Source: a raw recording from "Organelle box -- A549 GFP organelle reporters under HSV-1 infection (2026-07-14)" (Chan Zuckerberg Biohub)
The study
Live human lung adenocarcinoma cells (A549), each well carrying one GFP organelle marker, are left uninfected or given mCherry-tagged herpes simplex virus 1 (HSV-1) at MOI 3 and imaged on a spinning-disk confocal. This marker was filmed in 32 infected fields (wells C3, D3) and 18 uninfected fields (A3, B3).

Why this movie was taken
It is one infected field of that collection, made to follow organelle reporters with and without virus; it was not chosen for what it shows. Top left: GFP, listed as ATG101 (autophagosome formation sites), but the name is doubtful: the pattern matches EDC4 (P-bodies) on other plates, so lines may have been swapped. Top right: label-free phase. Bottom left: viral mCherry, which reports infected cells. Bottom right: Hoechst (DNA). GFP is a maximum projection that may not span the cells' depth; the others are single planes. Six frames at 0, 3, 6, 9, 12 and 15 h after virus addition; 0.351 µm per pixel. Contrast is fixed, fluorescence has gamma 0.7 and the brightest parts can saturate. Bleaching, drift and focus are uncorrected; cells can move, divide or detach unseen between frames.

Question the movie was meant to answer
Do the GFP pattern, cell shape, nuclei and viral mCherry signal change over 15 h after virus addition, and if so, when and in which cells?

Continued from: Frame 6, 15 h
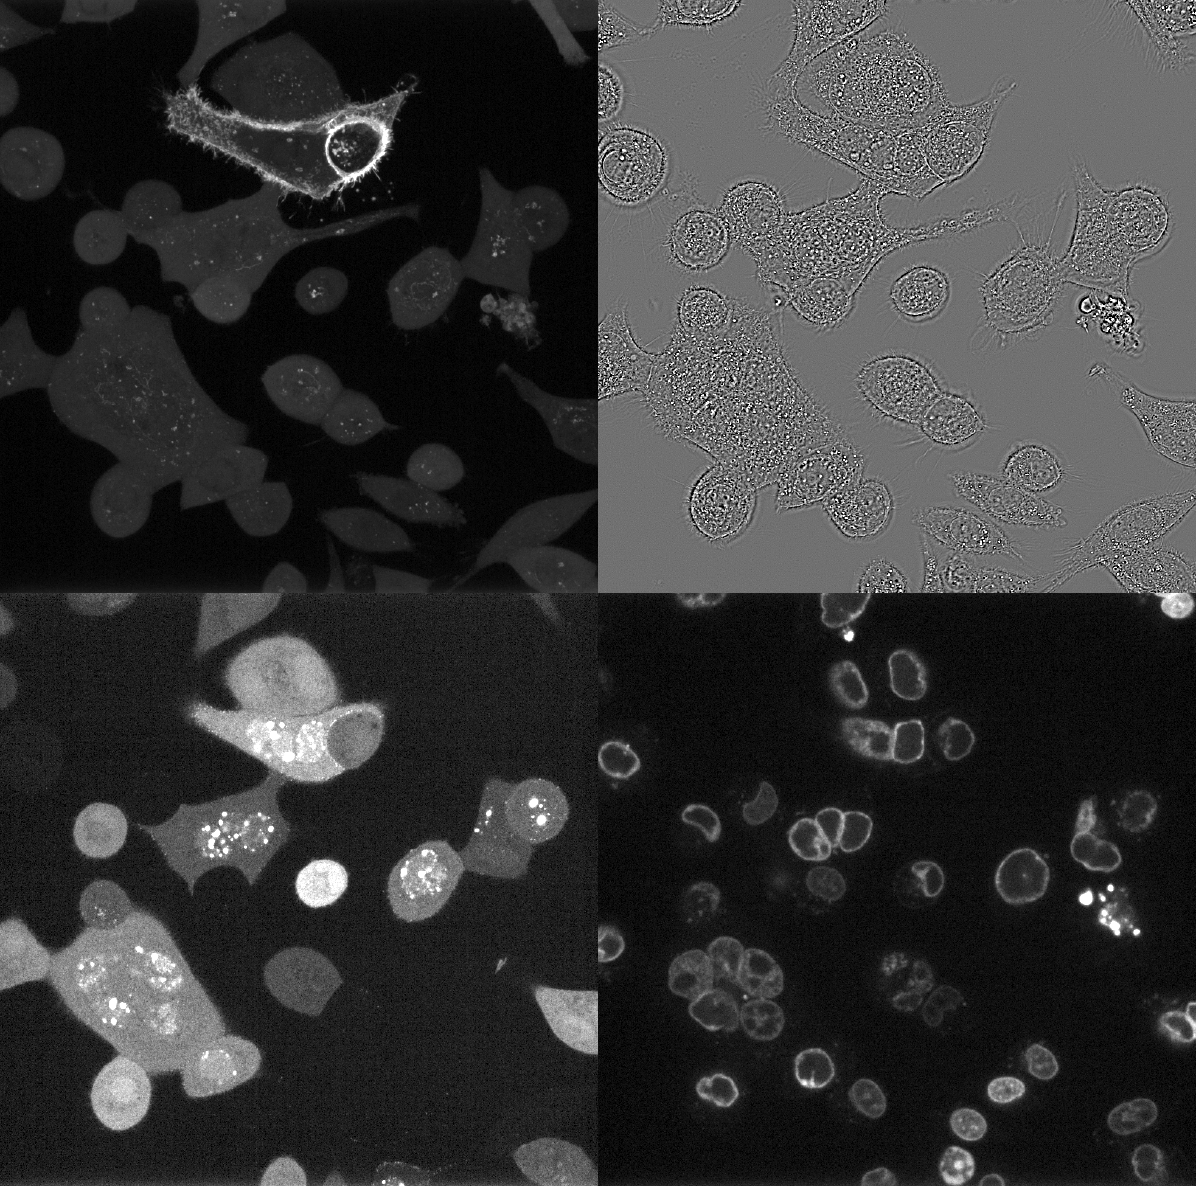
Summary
HSV-1 delivers its DNA to the nucleus, where viral genes and genome copies are made while host chromatin is pushed aside. At 0 h these A549 cells were mostly spread, with smooth nuclei and scattered GFP puncta. By 3 h several had retracted or rounded, but none had detectable mCherry. At 6 h mCherry was clear in two cells and barely detectable in two more, and some nuclei were hollowing, probably as replication compartments expanded. By 9 h about a dozen cells were positive, and about two-fifths of nuclei were hollow in Hoechst. Cells also shared cytoplasm, most likely through fusion driven by viral glycoproteins: one outline held about four nuclei, another two. At 12 h the larger held about five and a new one three. At 15 h mCherry was brighter and nuclear foci more numerous, but the syncytia had not gained nuclei. Neighbours progressed unequally: some spindle cells still had textured nuclei and no mCherry. One cell died by blebbing by 12 h; its DNA was already collapsed at 0 h, so the virus probably did not start this. GFP puncta persisted in infected and mCherry-negative cells.

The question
The movie answers most of it. It is clear for mCherry (absent at 0 and 3 h, first seen at 6 h, widespread from 9 h) and for nuclei (hollow in 12% at 6 h and about 40% at 9–15 h, some before visible mCherry, against 0–6% in uninfected fields). Cell shape changes from 3 h through retraction and rounding: cover fell from 65 to 38% of the field by 15 h, while two uninfected fields rose from 43 to 78% and from 70 to 98%, so sustained retraction goes with virus; any single early rounding is not assigned. Probable fusion is seen from 9 h. GFP puncta halve by 3 h, but uninfected fields lose as many or more, so that fall is not specific to virus. Puncta then recover here, without a difference between mCherry-positive and negative cells, while staying sparse in uninfected fields; another infected well recovered less, and cell flattening may contribute. Diffuse GFP fell about 46% here but 0–15% in two uninfected fields, so bleaching alone is unlikely. Marker identity remains uncertain.

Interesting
1. Nuclear hollowing can precede the reporter. The nuclei later grouped in the three-nucleus syncytium included rings at 9 h without clear mCherry; foci appeared at 12 h. The fusion may be expressed late. Fairly confident; test by staining ICP4 and ICP8 alongside mCherry.

2. mCherry takes two forms. Two round cells stay bright and diffuse despite hollowed nuclei, while flatter cells and syncytia develop nuclear foci, unevenly among nuclei sharing cytoplasm. This could reflect different infection stages or aggregation of the tagged protein: some fluorescent VP26 fusions form nuclear aggregates that often lack capsids (PMC3432071), though this virus's fusion is unknown. Moderately confident, because a single plane may miss foci; test with z-stacks, capsid staining and viral DNA labelling.

3. The overexpressor's GFP marks its edge and spikes, unlike the cytoplasmic puncta elsewhere. Two similar cells in an uninfected field show the same spiky, saturated outlines, so the pattern does not need infection. Here the label coats a neighbour's outline from 9 h, when one of the two nuclei also shares mCherry with that neighbour, as fusion would do; the other stays in a separate cell that becomes partly enclosed. The bright cells may be strays from a membrane-marker line or an overexpression artefact. Tentative; test by genotyping the line, membrane co-staining and fusion-deficient virus.

